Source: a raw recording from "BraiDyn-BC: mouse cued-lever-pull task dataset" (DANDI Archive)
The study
25 water-restricted, head-fixed mice were imaged over 15 sessions while learning to pull a lever with the right forelimb within 1 s of a tone and hold it for water. The collection links cortex-wide activity to movement and learning.

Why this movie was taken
It is one recording of many, not chosen for its content: male VG1-GC#85 (VGluT1-Cre::Ai162, 123 days), awake, training day 13. GCaMP6s in excitatory neurons reports population calcium, imaged through intact skull. Olfactory bulbs at top, visual cortex at bottom, left hemisphere on left. Left panel: blue-excited fluorescence, fixed contrast. Right panel: blue minus violet dF/F against each pixel's 25th percentile in this clip, -8.3% (black) to +32.2% (white); brighter means more active, though some blood-flow signal remains on vessels. 199 frames, 0-59.4 s, about 0.3 s apart, each averaging 9 raw frames, so faster events blur. No spatial scale. Tones (0.2 s): 3.8, 54.1 s (pull too short); 17.2, 33.6 s (successful); 40.0, 45.0, 49.5 s (missed). Water: 17.8, 34.2 s. Longest lever pulls: 3.9-5.4, 17.7-19.3, 20.7-24.6, 34.2-35.7 s; other, shorter pulls and many lick bouts occur, some outside trials.

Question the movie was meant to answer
Does activity across dorsal cortex change around tones, pulls, licking and water, where and when, and does it differ between trial outcomes?

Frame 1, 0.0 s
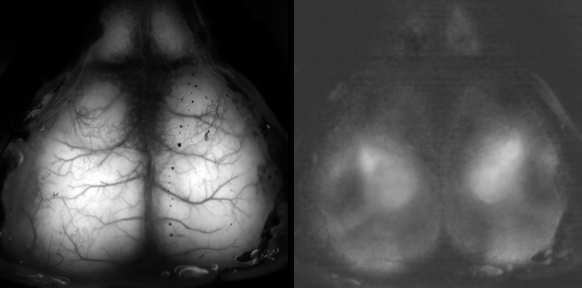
The dorsal cortex of this awake mouse is a set of connected maps, seen here through the skull: frontal and motor areas behind the olfactory bulbs, somatosensory areas beside and behind them, retrosplenial cortex along the midline and visual cortex at the back. Excitatory neurons carry GCaMP6s, so each pixel pools calcium entry from many spiking cell bodies and active processes; the slow indicator and 0.3 s averaging smooth out fast events. In other work, the left motor and forelimb somatosensory areas plan, drive and sense right-paw movement, while licking and general movement engage both hemispheres. The experiment asks how these areas behave around tone, pull, lick and water, and whether successful, too-short and missed trials differ.

The first tone is still 3.8 s away, yet the cortex is not quiet. A matched pair of patches, one per hemisphere, already sits well above the baseline, probably in limb and trunk somatosensory cortex, because each lies medial to a darker oval resembling the whisker barrel field. Both reach anterolaterally, and the right is somewhat brighter. Posterior cortex is moderately raised, while frontal and midline cortex stay closer to baseline. No lick or lever contact is recorded here, so neither explains the pattern. The load sensor shows about average body movement over these first 2 s, which fits posture adjustment or other body movement, though the body part is unknown.

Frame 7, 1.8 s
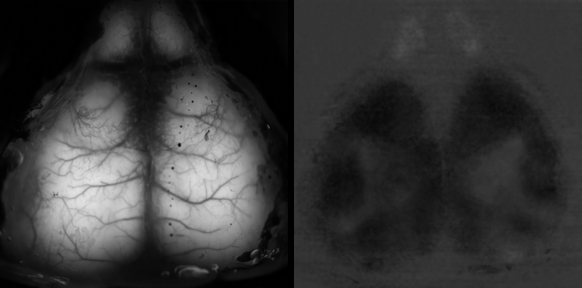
The dorsal cortex drops from sustained somatosensory activity into a widespread low state before any tone has sounded. The paired limb and trunk patches stay raised through about 0.9 s, with an arm of activity extending posterolaterally behind each presumed barrel field. Between 1.2 and 1.8 s nearly all of both hemispheres falls together. Frontal-motor and whisker cortex end clearly below baseline, while the right somatosensory patch fades last. This fast, bilateral fall suggests that shared drive to excitatory neurons was withdrawn, probably as a movement ended or arousal shifted, and the indicator then shed its calcium. The raw fluorescence dims too, though residual blood-flow signal could deepen the trough.

The olfactory bulbs follow their own course: both brighten from 0.6 s, peak near 0.9-1.2 s and fade. The mitral and tufted cells there express VGluT1, so a bout of sniffing is a plausible cause, but breathing was not shown.

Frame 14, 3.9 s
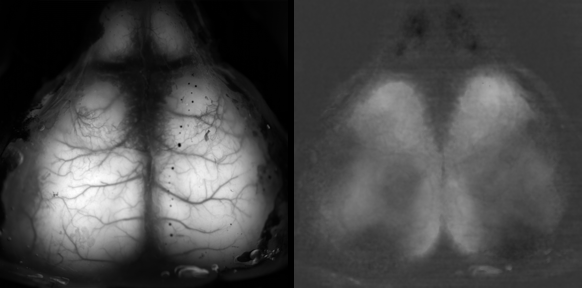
The cortex leaves its trough and mounts a frontal-led activation that starts before the tone. The low state deepens through 2.4 s, then medial frontal-motor cortex is raised in both hemispheres by 3.0 s. Lateral patches, probably whisker cortex, peak near 3.3 s while the limb and trunk areas between them stay suppressed, reversing the opening pattern. By 3.6 s activity has spread anterolaterally through motor cortex and back along retrosplenial cortex, and by 3.9 s nearly all areas are rising, with posterolateral visual cortex lagging.

The tone at 3.8 s cannot have caused the earlier rise. The pull begins about 0.1 s after it, probably too soon for a tone-driven reaction, so this mouse may have been preparing a self-timed pull. No lick has been sensed and the load sensor reads only 0.3 of its session average, so feedback from licking or vigorous body movement does not explain the rise; preparation, whisking or arousal remain possible. Motor activity is not biased to the left, arguing against a purely right-forelimb command. The bulbs fall below baseline and stay there, so their excitatory activity is not following the cortex.

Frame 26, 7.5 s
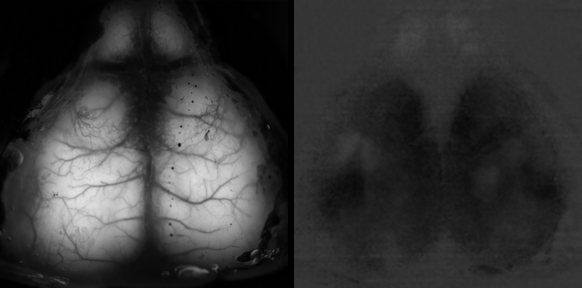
During the pull, excitatory activity moves from frontal-motor and retrosplenial cortex into limb and trunk somatosensory cortex, then collapses. Licking starts at 4.0 s, and the load sensor more than doubles its session average over 4-6 s, so lever, tongue and body are all moving. At 4.5 s the left patch, contralateral to the pulling paw, stands out first (about 20% against 13% on the right), with its focus anterolateral near the expected forelimb area, so paw touch and proprioception probably contribute. By 5.1 s the right patch matches it, and by 5.7 s both are strong around dim barrel fields while frontal cortex has faded. This bilateral spread fits whole-body movement. The sharp midline streaks at 4.5 s follow vessels and probably reflect brain motion or blood flow.

The patches outlast this pull's end at 5.4 s, but the mouse keeps licking and pulls again at 6.0-6.4 s, so continued movement explains much of that persistence. The olfactory bulbs brighten by 6.3 s, and paired visual areas stand out at 6.9 s as other cortex falls. By 7.5 s, about 1 s after licking and pulling stop, nearly all cortex is below baseline, repeating the opening sequence. That recurrence favours a movement- or arousal-linked cycle; the absence of water cannot be isolated as its cause.

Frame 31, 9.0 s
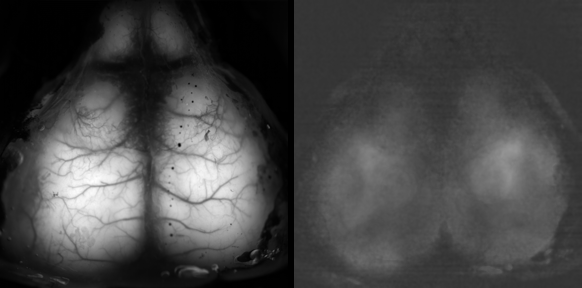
The cortex reaches another deep trough and then reactivates from the front and back edges inward, this time with no tone and none of the long pulls under way, but ahead of a spontaneous lever contact at 8.6 s and licking that starts with it. Suppression is deepest near 8.1 s in anterolateral frontal-motor cortex and in the left limb and trunk area. Medial frontal cortex is already recovering on both sides by then, and by 8.4 s it is raised along with a left visual patch, while the limb and trunk areas stay low. By 8.7 s excitation has spread through frontal, lateral somatosensory and retrosplenial cortex, and by 9.0 s the limb and trunk areas dominate, more strongly on the right.

This resembles the sequence around the first pull: medial frontal cortex recovers before lick and lever contact, and limb cortex climbs once they begin. Preparation followed by movement feedback would give this order, although arousal could drive it too. The brief contact does not produce a left-first response; the right-sided bias contrasts with the long pull and leaves a right-paw contribution there plausible. The bulbs dip below baseline as medial frontal cortex rises, then nearly recover, again out of step with cortex.

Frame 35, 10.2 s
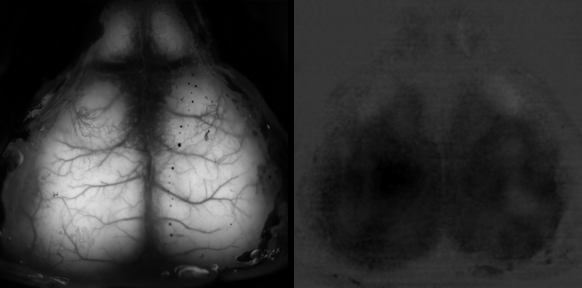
The cortex ends its third activation and falls back into a deep low state soon after a short spontaneous action: the mouse touched the lever at 8.6 s and licked until 9.2 s, without tone, long pull or water. The activation is therefore not trial-specific, but it is tied to movement. At 9.3 s the limb and trunk areas are still strong around the dim barrel fields, but medial frontal cortex is already fading. By 9.6 s medial frontal and retrosplenial cortex are low while lateral somatosensory and visual patches persist, and by 9.9 s nearly all areas have dropped. The left limb and trunk area ends lowest, the right somatosensory cortex fades later, and anterolateral frontal cortex, mainly on the right, is spared.

The olfactory bulbs brighten together at 9.3 s, peak near 9.6 s and fade by 10.2 s. This is their third rise near the end of a cortical activation, so my earlier view that they follow their own course needs refining: they may be coupled at a delay, perhaps through sniffing. Delayed blood-volume changes could deepen the cortical trough.

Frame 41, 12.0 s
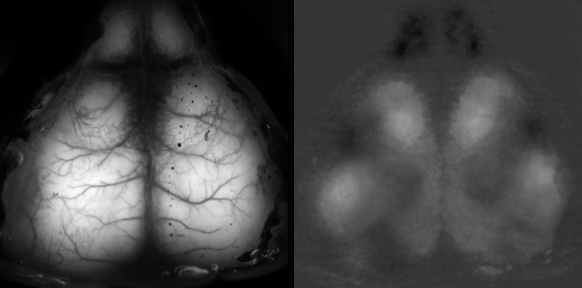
The cortex sinks to its deepest trough yet, then reactivates for a fourth time with frontal-motor and whisker cortex leading, with no tone, lick or lever contact since the lick bout ended at 9.2 s. Anterolateral frontal patches rise weakly at 10.5 s and fade, while limb and trunk areas and posterolateral visual cortex fall to about 11.1 s. Medial frontal cortex and the right presumed barrel field then stir. By 11.7 s both frontal areas and both barrel fields have surged, the left barrel field strongly, and by 12.0 s limb, trunk and visual areas are catching up.

This repeats the order before the first pull, so that sequence does not require an overt pull or lick to start it. Motor mapping in other mice places whisker motor cortex in this medial frontal position and jaw cortex further lateral (PMC6859494), so whisking with general arousal would fit; preparation for the next action could also contribute. The load sensor is at one of its lowest values over 10-12 s, so strong body movement is not needed. Frontal onsets near 2.7, 8.4 and 11.4 s are unevenly spaced, more like behavioural bouts than a fixed rhythm. Delayed blood-volume changes may deepen the trough.

The olfactory bulbs fall from 10.8 s and stay low, supporting a delayed or opposed relation to cortex.

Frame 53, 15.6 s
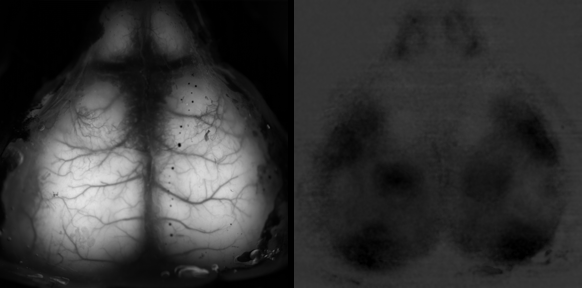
The cortex completes its fourth activation by passing excitation from frontal-motor and whisker cortex into limb and trunk somatosensory cortex as the mouse begins to move, then falls silent before the second tone. Licking runs from 12.2 to 13.5 s with short pulls at 12.4-12.8 s and 13.2 s, and body load is well above average over 12-14 s. At 12.6 s activity is broad, with visual cortex joining. It eases at 12.9 s and rises again with the second pull, and by 13.8 s the limb and trunk areas dominate in both hemispheres, an arm again runs posterolaterally on the left, and the barrel fields that led are dim. The handover therefore follows the change from a frontal-whisker state to licking, lever and body movement, so limb feedback is a likely drive, with activity travelling between connected areas as a further possibility. The right limb and trunk area fades last at 14.4 s.

The trough, with licking and pulling stopped, is uneven. By 15.6 s the left limb and trunk area, anterolateral frontal and posterolateral visual cortex are lowest, while medial frontal cortex is near baseline and the left barrel field is less suppressed than at 15.0 s. Areas that activated early may be recovering first.

The olfactory bulbs rise by 12.6 s, peak around 13.2-14.1 s and then drop, supporting a delayed coupling that begins mid-activation rather than only at its end.

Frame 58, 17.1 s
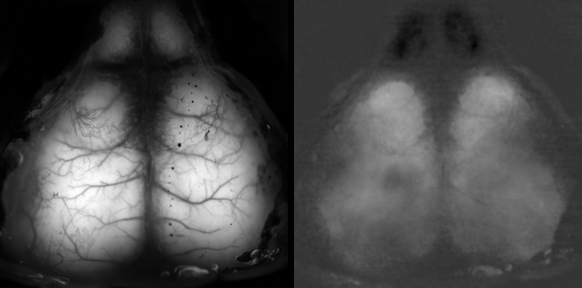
The cortex launches a fifth frontal-led activation before the second tone at 17.2 s, while the mouse is nearly still. Frontal-motor cortex begins recovering in both hemispheres by 15.9 s, while limb, trunk and posterolateral visual cortex are still near their lowest. By 16.5 s excitation surges through frontal cortex and both presumed barrel fields, yet limb and trunk areas stay suppressed until 16.8 s. They then rise abruptly, with visual cortex, leaving only a small weaker core on the left at 17.1 s.

The frontal onset, over 1 s before the tone, cannot be a response to it; the final broad rise could include some tone response only if this frame's averaging overlaps the tone. No lick or lever contact has been sensed since 13.5 s, and body load was almost nil over 14-16 s, so overt licking or pulling is not the cause. Whisking, arousal or self-timed preparation could drive it. The too-short trial also began during a frontal-led rise, so this state alone does not predict success. Neither hemisphere clearly dominates frontally, giving no sign of a purely right-paw command.

The olfactory bulbs sink further as cortex rises, again opposing its early phase.

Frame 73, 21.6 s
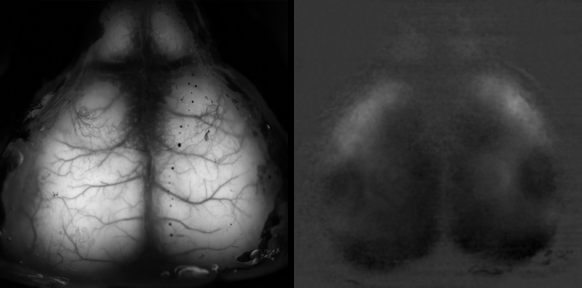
The successful trial carries excitation from frontal cortex into limb and trunk somatosensory cortex, much as the too-short trial did. Licking starts at 17.3 s, just after the tone, and limb areas are already climbing on both sides before the pull at 17.7 s, so the pull alone cannot have started them. By 18.0-18.3 s, after pull onset and water, frontal activity has dropped while visual areas and a left anterolateral limb focus are raised, with the left only modestly ahead. That focus, contralateral to the pulling paw, fits forelimb touch and proprioception. The right side matches it by 18.6-19.2 s while body load doubles, indicating wider movement. Both patches outlast this pull, through another at 19.7-20.2 s, and the bulbs brighten near 20.1 s, late in the activation as before.

A third pull, the longest, begins at 20.7 s, yet limb and trunk cortex collapses by 21.6 s, so holding the lever does not require sustained high activity there. Instead, anterolateral bands stay active in both hemispheres, standing out as visual and medial areas fall below baseline. Their position overlaps frontal mouth and jaw cortex described in other mice (PMC6859494), but the lick sensor has been silent since 18.9 s. Licking therefore does not explain them; unsensed jaw movement or swallowing, or holding the lever, could. A weaker band appeared near 10.2 s, also without licking or water, so they cannot be read as a reward response.

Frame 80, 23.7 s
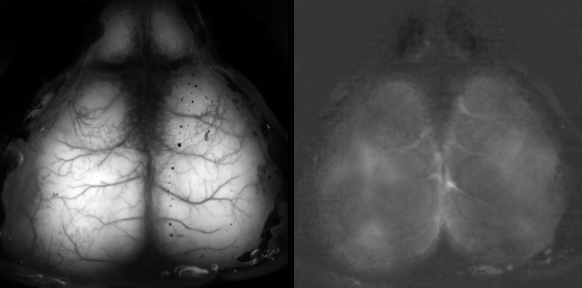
The cortex runs through a trough and into a sixth frontal-led activation while the lever is still held, with no tone or water, so a steady pull does not set a steady cortical state. The anterolateral bands fade by 22.8 s although no licks are sensed either during or just after them, so a lick bout ending cannot explain their loss. Limb and trunk areas are deepest around 22.2-22.8 s, somewhat more so on the left, opposite the pulling paw.

Medial frontal-motor cortex then rises on both sides by 23.1 s. Licking resumes at 23.4 s, when retrosplenial cortex and both presumed barrel fields have joined, and nearly all cortex follows by 23.7 s, the right posterolateral visual area last. A left visual patch comes and goes before this broad rise. Frontal cortex thus leads a new lick bout by about 0.3 s, and the broad recruitment comes with it; preparation to release at 24.6 s is also possible. Bright midline streaks at 23.7 s follow vessels and are probably motion or blood flow.

The olfactory bulbs sink below baseline by 22.8 s, again opposing the early cortical rise.

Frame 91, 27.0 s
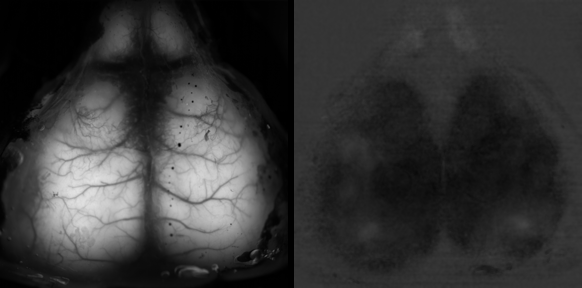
The sixth activation passes from frontal cortex into limb and trunk somatosensory cortex, then collapses after the lever is released. Both limb and trunk areas are already strong at 24.3 s, before release at 24.6 s, so release cannot have started this handover, although movement leading up to it could contribute. The left area has the sharper anterolateral focus, opposite the pulling paw, consistent with forelimb input, but the strong right-sided partner again points to wider body movement. Both stay high through 25.2 s around dim barrel fields, then weaken by 25.8 s.

The decline is uneven: at 26.4 s medial frontal cortex is below baseline while left anterolateral somatosensory and right visual cortex remain raised. By 27.0 s nearly all cortex is deeply suppressed, with small posterior patches, probably visual, less affected on both sides. Release, indicator decay, an arousal shift and delayed blood-volume change could all contribute.

The olfactory bulbs recover at 24.3 s, are bright from 24.9 to 26.4 s and outlast the somatosensory peak, supporting delayed coupling to cortex.

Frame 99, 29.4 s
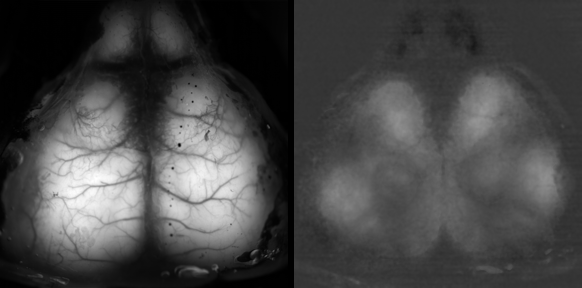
The cortex starts a seventh frontal-led activation with no tone, water or long pull, and this time it builds in two steps, the second coinciding with movement. After the trough bottoms near 27.6 s, medial frontal-motor and retrosplenial cortex recover by 27.9 s. Frontal cortex and both presumed barrel fields are strong by 28.2 s. At 28.5 s the limb and trunk areas darken again, especially on the left, while the barrel fields stay high. Local inhibition, loss of limb input or delayed blood-volume change could each explain that contrast.

By 29.1 s the frontal and whisker signals have eased and limb and trunk cortex has climbed back toward baseline, yet no full handover follows. Instead, frontal and whisker cortex surge again at 29.4 s, more strongly and with broader cortical recruitment, just as licking and a short pull start at 29.3 s. The first step has no lick or lever contact and would fit whisking or arousal alone; the second accompanies overt action. A first frontal-whisker rise therefore does not guarantee immediate movement or limb and trunk activation.

The olfactory bulbs drop below baseline by 28.2 s and begin recovering at 29.4 s, again opposing the early cortical phase.

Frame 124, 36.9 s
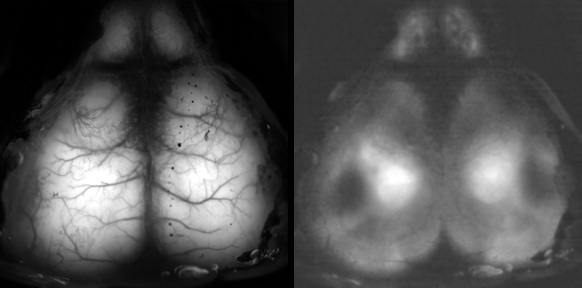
The second successful trial recruits the forelimb region on the unexpected side, and does so from the moment licking begins. The seventh activation first completes its handover during licking up to 31.0 s: limb and trunk cortex dominates by 30.6 s, more strongly on the right, then weakens toward baseline by 33.0 s and reaches a broad trough at 33.3-33.6 s, when the tone sounds. This low state differs from the frontal-led rises before the first two tones, so success does not require cortex to be already active then.

Licking starts at 33.7 s, and by 33.9 s nearly all cortex has risen, with a compact right anterolateral focus already ahead of its left partner (about 10% against 4%). By 34.2 s, as the pull starts, it reaches 26% against 7%. It leads on the same side as the pulling paw and before lever contact, so pulling-paw touch did not start it; left-paw bracing or touch is plausible. This weakens my earlier reading of left-first responses as pulling-paw input. Both limb and trunk areas are strong by 35.7 s and stay high at 36.9 s, over 1 s after release, while body load stays well above average, suggesting continued movement beyond slow indicator decay.

The olfactory bulbs are bright to 33.0 s, fade to baseline as the trough deepens, flicker up at 34.5 s, dip by 35.7 s and recover by 36.9 s, again out of step with cortex.

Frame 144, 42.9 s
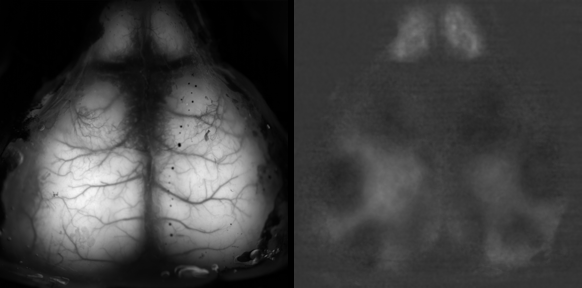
The limb and trunk somatosensory cortex sustains its activity well beyond the rewarded pull, then winds down through a missed trial. Both medial limb areas hold a plateau of about 30% or more from 36.0 to about 38.4 s, nearly 3 s after release, so indicator decay alone cannot explain them; the left saturates the display, so its exact peak is hidden. The mouse is still licking at 37.3-40.3 s and body load stays near 1.8 times average, so continuing body movement is the likely drive. The areas weaken from 39.0 s, recover slightly around 41.4-42.0 s, when a short lick bout occurs, and are only just above baseline by 42.9 s, when most other cortex is low.

The tone at 40.0 s falls on this decline and inside the ongoing lick bout. By 40.8 s frontal cortex is lower, not higher, and no frontal-led surge appears in between. The arms behind the barrel fields stand out then, but both were already raised before the tone, so I cannot call them tone-evoked. The miss did not come from an inactive mouse: it was licking and moving but did not pull, so competing behaviour or lack of motivation could explain it; one trial cannot decide.

The olfactory bulbs dip at 37.8 s, brighten strongly by 39.9 s, peak again higher at 41.1-41.4 s and then drop by half, again lagging cortex.

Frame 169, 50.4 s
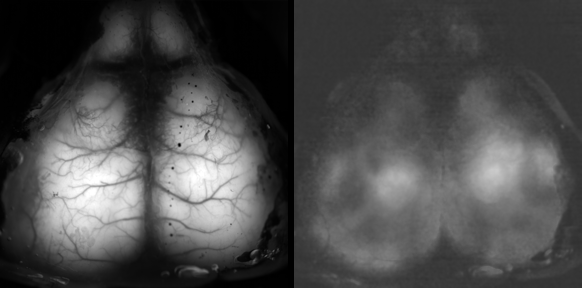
The cortex runs a full activation through one missed trial and starts another after the next, and in both the mouse licks without pulling, so these misses are wrong or withheld actions rather than an inactive cortex. Medial frontal and retrosplenial cortex are already mildly raised at 44.1 s, before the 45.0 s tone, while lateral cortex is suppressed; the frontal rise peaks at 44.4 s and retrosplenial cortex keeps climbing. By 45.3 s nearly all areas have risen, limb cortex jumping from baseline to about 10% as tone and licking begin together at 45.0 s, so tone and lick responses cannot be told apart.

Limb and trunk cortex then takes over on both sides during licking that lasts to 47.3 s and above-average body load. At 46.8 s it includes anterolateral foci, probably forelimb; by 48.0 s the medial cores dominate, perhaps hindlimb and trunk. No lever contact is registered, so body movement without a pull fits.

By 49.2 s cortex has collapsed except for faint limb cores and posterior patches. The 49.5 s tone falls at this trough, licking follows at 49.7-50.3 s, and limb cores rise first, by 49.8 s, ahead of frontal cortex. By 50.4 s limb and trunk cortex is strong again, with frontal and lateral activity favouring the right. This rise follows the tone, but tone and movement contributions cannot be separated. The bulbs are bright at 46.8-48.0 s and faint at 50.4 s, keeping their delayed relation to cortex.

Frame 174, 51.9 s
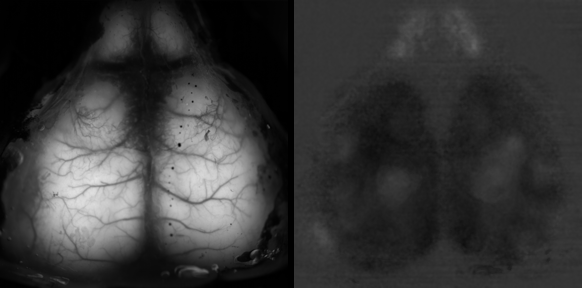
The missed trial ends with limb somatosensory cortex engaged unequally in the two hemispheres, then a collapse within about a second. At 50.7 s the right limb area peaks as a long band reaching anterolaterally into presumed forelimb cortex. The left stays a compact medial core, probably hindlimb or trunk. Left-paw movement or bracing without matching right-paw input would fit, as would the absence of an adequate pull, but paw movements are not shown.

Frontal cortex is already fading by 51.0 s, and limb cortex follows from 51.3 s. Small paired frontal patches briefly stand out at 51.3-51.6 s, possibly motor areas coupled to the limb cores. By 51.9 s most cortex is below baseline, with only faint limb cores and a left posterolateral patch spared. Withdrawn drive probably starts the fall, and delayed blood-volume change may deepen it.

The olfactory bulbs brighten by 51.0 s, as limb activity begins to decline, and outlast it, keeping their usual lag.

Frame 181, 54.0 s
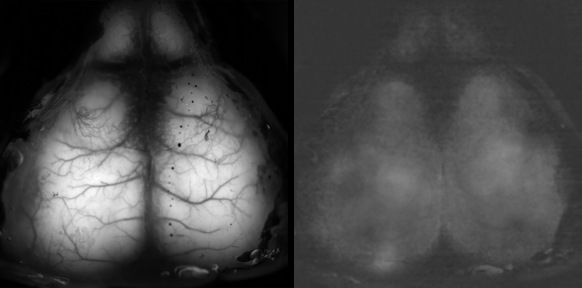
The cortex makes a brief whisker-motor activation while the mouse is almost still, then a broad rise that starts before the 54.1 s tone. Limb cores persist at 52.5 s as paired medial frontal patches appear. By 52.8 s these patches and both presumed barrel fields, the right more strongly, stand out while limb cores fade and posterolateral visual cortex is suppressed. No lick or lever contact is sensed and body load is at its lowest over 52-54 s, so this pattern needs neither. In other work, whisker sensory and motor cortex activate together, so a short whisking bout is plausible, though whiskers are not shown.

By 53.4 s that activity is gone and anterolateral cortex, probably forelimb and mouth areas, is deeply suppressed in both hemispheres. Medial frontal cortex recovers by 53.7 s, licking starts at 53.9 s, and nearly all cortex is raised at 54.0 s, more on the right. The tone cannot have started this rise, although this frame's averaging may include it; the frontal recovery leads the licks, while the broad rise comes with them. Similar states preceded both too-short and successful trials, so this one does not predict outcome.

The olfactory bulbs fade from 52.8 s but are faintly raised at 54.0 s with cortex, so their opposition to its early rise is not absolute.

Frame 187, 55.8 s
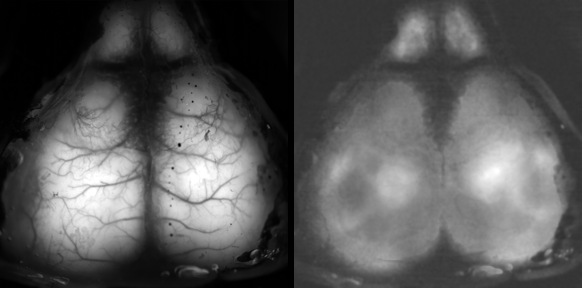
The too-short trial first engages presumed forelimb cortex in both hemispheres, then spreads into a second, cortex-wide activation. At 54.3 s, around tone offset, compact anterolateral foci appear on both sides, and by 54.6 s the right is clearly stronger. The mouse is licking from 53.9 to 54.4 s and touches the lever only briefly at 54.2 s, 0.1 s after the tone, probably too soon to be a reaction to it; paw movement or bracing fits the foci, but tone, lick and pull overlap too closely to separate. In the first too-short trial the left focus led, so failed pulls share no consistent side, again weakening a simple reading as right-paw input.

The weight then moves to the medial limb and trunk cores by 54.9-55.2 s, with a right posterolateral arm, as frontal cortex fades and the left barrel field darkens. Instead of collapsing, frontal and nearly all other cortex rises from 55.5 s, just as licking resumes at 55.4 s, and the right core reaches about 30% at 55.8 s. Renewed licking and body movement after the failed attempt is therefore the likely drive, with arousal possible.

The olfactory bulbs climb from 54.9 s and are strongly bright at 55.8 s, lagging the first response but rising together with the second.

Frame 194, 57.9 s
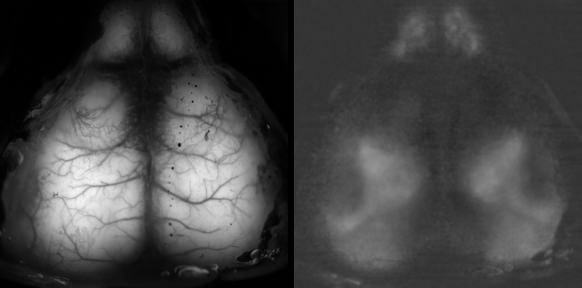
The second activation after the failed pull moves through the limb map from presumed hindlimb or trunk cortex into presumed forelimb cortex, then loses its frontal and midline part while limb cortex stays active. On the right, the medial core shares its peak with an anterolateral focus at 56.1 s, and by 56.4 s that focus is strongest. The left counterpart becomes distinct only at 57.0-57.3 s, when it rises to about 21% as the right falls. The lever is pulled at 56.9-57.1 s, so this late left focus, contralateral to the pulling paw, fits forelimb input from that pull; the earlier right focus, before the pull, may reflect the left paw or bracing. This reverses the forelimb-to-core order seen just after the tone, so spread through the limb map has no fixed direction. Successive limb movements fit better than a stereotyped wave, and body load is more than twice average over 56-58 s.

Frontal and midline cortex fall sharply from 57.0 to 57.6 s, as licking and the pull end, and settle near baseline by 57.9 s. Limb bands, posterolateral arms and lateral visual patches fade more slowly and remain near 10%, suggesting that broad drive is lost before local sensory input, though indicator decay also contributes.

The olfactory bulbs dim by 57.3-57.6 s alongside frontal cortex, while limb cortex persists, so their usual lag breaks down here.

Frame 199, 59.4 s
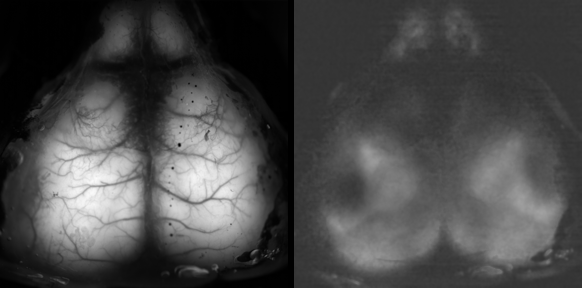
The cortex ends the clip with a reactivation that starts at the back, unlike the earlier frontal-led bouts, and it does so during another spontaneous pull, at 58.1-59.0 s. Visual patches and posterolateral arms weaken through 58.2-58.5 s, while both limb somatosensory bands stay above baseline, the left anterolateral focus slightly ahead as expected for the pulling paw. Paired strips beside the posterior midline, probably retrosplenial and adjoining medial visual cortex, emerge faintly at 58.5 s and clearly by 58.8 s. By 59.4 s, excitation fills visual cortex and both posterolateral arms, the right more prominently. Frontal cortex is only beginning to recover, and the left barrel field stays dark.

Licking at 58.5-58.9 s and a new lever contact at 59.4 s accompany this rise, but no tone or water. Overt action here proceeds with frontal cortex near baseline, so a frontal surge is not needed for every pull or lick. Movement-related, visual or arousal input could drive the posterior areas. Residual blood flow might contribute near the midline, but spread across both visual areas favours neural activity. The olfactory bulbs fade as posterior cortex rises but stay faintly raised. Across the clip, recurring bouts outside trials prevent a clear outcome-specific signature.

